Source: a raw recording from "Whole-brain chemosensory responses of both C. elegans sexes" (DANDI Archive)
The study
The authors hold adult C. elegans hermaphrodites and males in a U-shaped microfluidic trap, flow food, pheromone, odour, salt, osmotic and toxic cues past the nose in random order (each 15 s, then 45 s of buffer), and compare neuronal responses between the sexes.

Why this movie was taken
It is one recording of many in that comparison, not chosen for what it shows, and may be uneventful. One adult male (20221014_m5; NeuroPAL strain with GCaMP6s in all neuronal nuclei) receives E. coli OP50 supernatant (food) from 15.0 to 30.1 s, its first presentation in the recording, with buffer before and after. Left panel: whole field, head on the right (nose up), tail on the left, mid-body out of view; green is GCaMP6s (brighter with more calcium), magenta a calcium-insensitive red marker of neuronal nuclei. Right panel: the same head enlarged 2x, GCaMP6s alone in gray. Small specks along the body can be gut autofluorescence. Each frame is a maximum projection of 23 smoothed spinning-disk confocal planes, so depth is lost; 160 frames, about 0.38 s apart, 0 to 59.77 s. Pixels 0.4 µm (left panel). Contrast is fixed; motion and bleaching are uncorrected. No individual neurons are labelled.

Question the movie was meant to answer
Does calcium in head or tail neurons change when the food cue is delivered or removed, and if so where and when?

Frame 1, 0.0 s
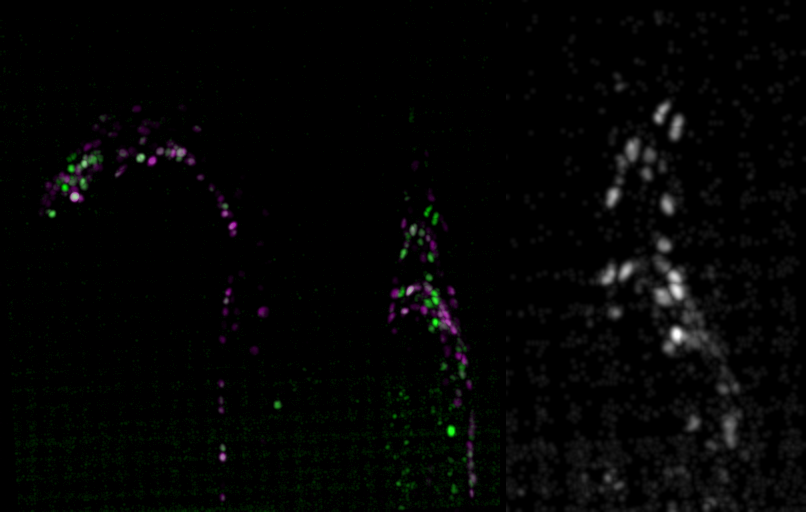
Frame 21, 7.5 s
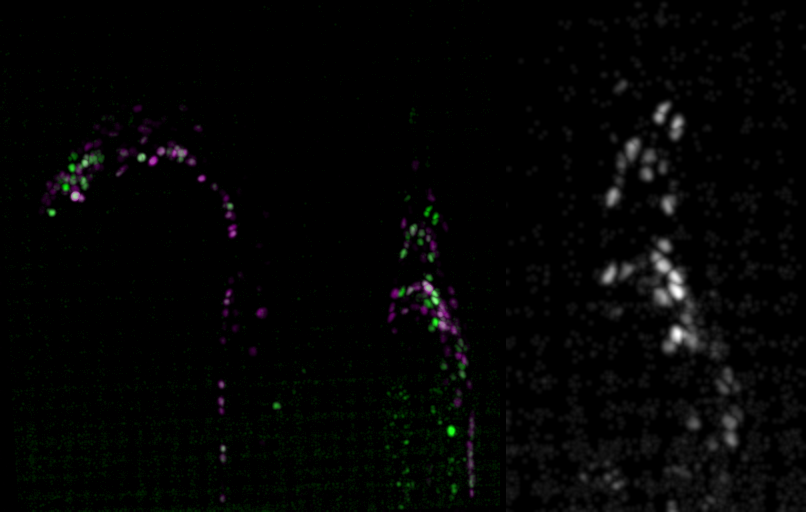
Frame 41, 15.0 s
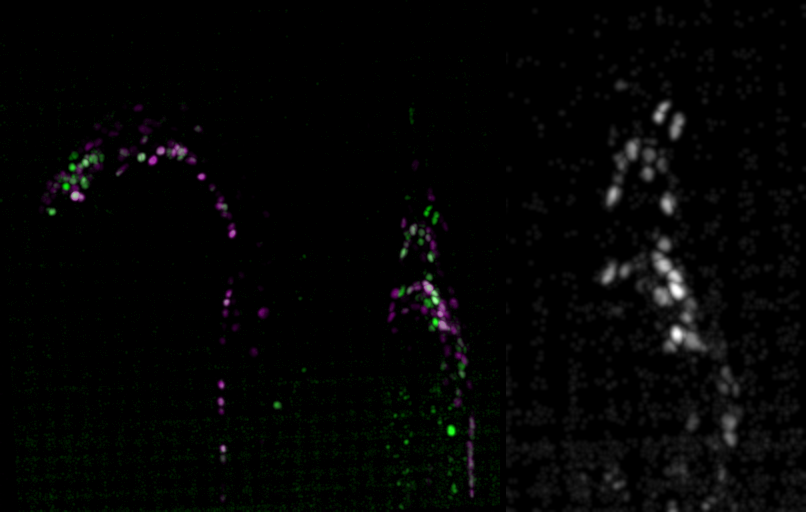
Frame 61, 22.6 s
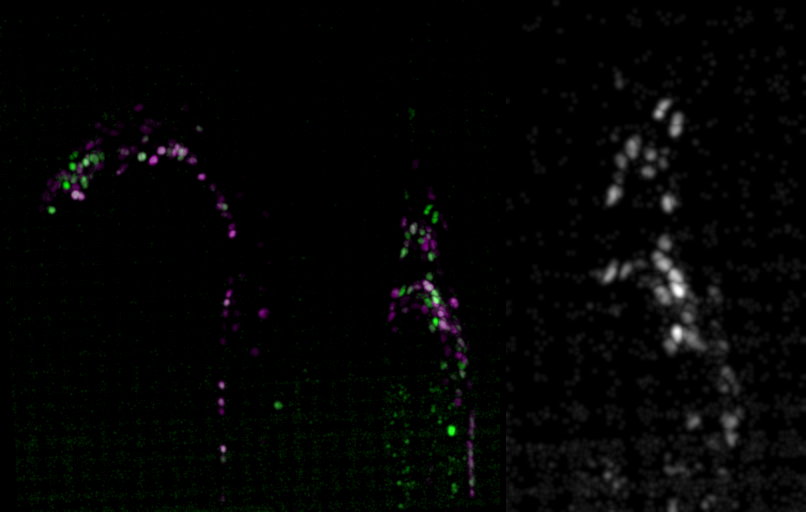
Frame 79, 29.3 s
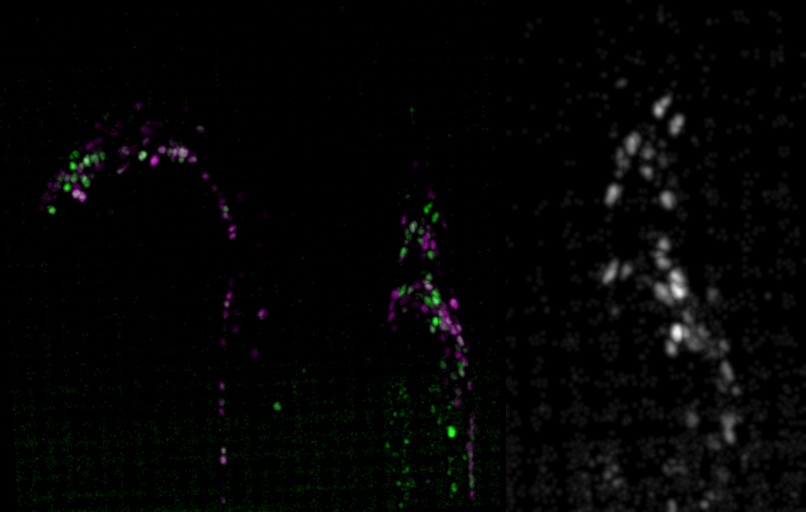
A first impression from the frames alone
The nominally calcium-insensitive marker carries the dynamics, and the GCaMP6s channel shows a sparse, mostly steady subset. Seen: several nuclei change several-fold in the marker channel beside steady neighbours, including the food-responsive pair, which barely shows in the GCaMP6s channel; where both channels show a nucleus, they change in the same direction. The GCaMP6s panel shows a limited set of bright nuclei, many of them constant all minute, while the marker channel shows the wider neuronal population. Known: this strain expresses GCaMP6s in all neuronal nuclei, and NeuroPAL also carries fluorophores restricted to neuronal subsets. Inference: the two channels may be exchanged, with the sparse channel holding a subset fluorophore plus calcium-signal bleed-through. If so, any ratio of the channels would distort or invert responses.

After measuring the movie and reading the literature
Calcium and marker channel labels look swapped
In six worm brain recordings the colour labelled as a calcium-insensitive marker is the one that best follows neuronal activity, while the colour labelled as calcium looks like a mostly constant label plus a leak of a few percent of that activity signal, so the two labels are most likely swapped in these movies.

A calcium-insensitive nuclear marker should change only with bleaching and movement. The three tests that would settle the labels, metadata with indicator and excitation, the NeuroPAL colour stack and the deposited traces, could not be run. What follows rests on pixels of six rendered movies.

When food arrives in this male, an anterior head nucleus rises in 'marker' magenta from 0.53 to 8.52 and returns to 0.49 (about 0.7, 14.5, 0.65 after correcting the magenta ceiling), with half-rise at 17.3 s and half-fall at 32.3 s. The gray 'GCaMP6s' panel follows at 0.03, 0.17, 0.02, about one percent of the change. Its partner rises about four-fold in magenta and barely in gray. Both are visible by eye.

Across six animals, 88 nuclei changed more than two-fold in either channel. The channels covaried in 84, and the change was larger in magenta in 64. It was larger in green in 24, including 5 of 8 in the copper-treated male and 11 of 25 here, so the first reader's 'sparse, mostly steady' green is only partly right: in this movie 20 of 73 green-visible regions exceed two-fold against 23 of 80 in magenta. Magenta is clipped at the display ceiling in every frame, which explains some of these cases, not all.

The direction of the leak is the firmest result. Of 189 bright green objects, 178 have less than half the magenta that a green-to-magenta leak would require. A magenta-to-green leak of 3-8% fits, and is not a colour-overlay effect because the gray panel shows it. The slopes vary between movies and cells.

Could the rendering have produced this? Maximum projection can merge cells at different depths, and smoothing can mix neighbours, which may account for some outliers and negative correlations; one-minute excerpts hide slow bleaching. None of these would make a 15 s food-locked step in the wrong colour. The rendering or captioning step could, however, be where the labels were exchanged.

Inferred, not tested: green is a 488-excited long-wavelength channel dominated by a subset fluorophore, probably CyOFP. The nearest paper opened, PMC8657457, shows a green indicator leaking slightly into such a channel and no leak back. Brighter gut specks in green speak against a long-wavelength channel.

The movie's question is best read from magenta: food evokes a sharp reversible response in an anterior head pair, and the buffer movie has no cell passing the same test in either channel. As a finding, this is a labelling and crosstalk artefact, useful to people reusing the data but not new biology. The paper was not available, so nothing is said about the authors' analysis.

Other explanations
Captions correct, GCaMP in green leaking into magenta: about 3%. 178/189 G-bright ROIs lack the required R; the food pair changes tens of times more in R than in gray in absolute units.

Both channels carry calcium-sensitive signal of comparable origin, with differing static backgrounds: about 4%. It would fit the copper movie (G larger in 5/8) and 24/88 overall.

Overlay colour mixing: rejected. The gray panel, which contains no magenta, covaries with R.

Motion or focus: about 1%. Locally tracked 15 s step beside steady neighbours; motion does explain split-lobed residuals in bright green nuclei.

Photoconverted red GCaMP (PMC4575167): under 1%; reduced calcium sensitivity.

Static part of green is another NeuroPAL fluorophore: about 25%. TagRFP-T is pan-neuronal, which fits the sparse pattern poorly.

Bleaching: mean falls only about 5-8%; cannot make reversible steps.

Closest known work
PMC8657457 (opened, passages) is nearest: a green-yellow calcium indicator leaks slightly into a 488-excited long-Stokes red channel and CyOFP1 does not leak into green. Same direction of leak; differs in being cultured cells. What is left as new is only that these six movies carry exchanged labels.
PMC8367385 (opened, passages): NeuroPAL channel table with CyOFP at 488/589-625 nm; no leak test.
PMC11228852 (opened, passages): fluorophores in each NeuroPAL + GCaMP6s neuron; its crosstalk concerns optogenetic actuators.
PMC12637446 (opened, passages): whole-brain GCaMP6s and mNeptune with CyOFP landmarks and a green-to-red ratio; no exchange reported in the passages read.
PMC4575167 (opened, passages): red-photoconverted GCaMP, a rival.
PMC10959381 (opened, passages): the red channel is typically constant apart from bleaching and movement, unlike R here.
PMC10494711 and PMC8488019 could not be opened.

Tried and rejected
Whole-region rigid registration left motion residuals and made both channels look equally variable (median CV 0.098 G, 0.073 R at G peaks); replaced by local tracking.
A first peak list gave 1171 mostly background ROIs; replaced by 66-102 per movie.
Selecting nuclei by R alone favours R; repeated with symmetric selection, which weakened the claim to 64/88.
R conversion to a ceiling of 255 was wrong; the ceiling is 165. My earlier 'one tenth' slope becomes about 3-8%.
h6 y189 x416 is a tracking jump in both channels.
y229 x429 in a check is a different, slowly varying cell.
Naming the responsive pair was not attempted, as depth and colours are lost.

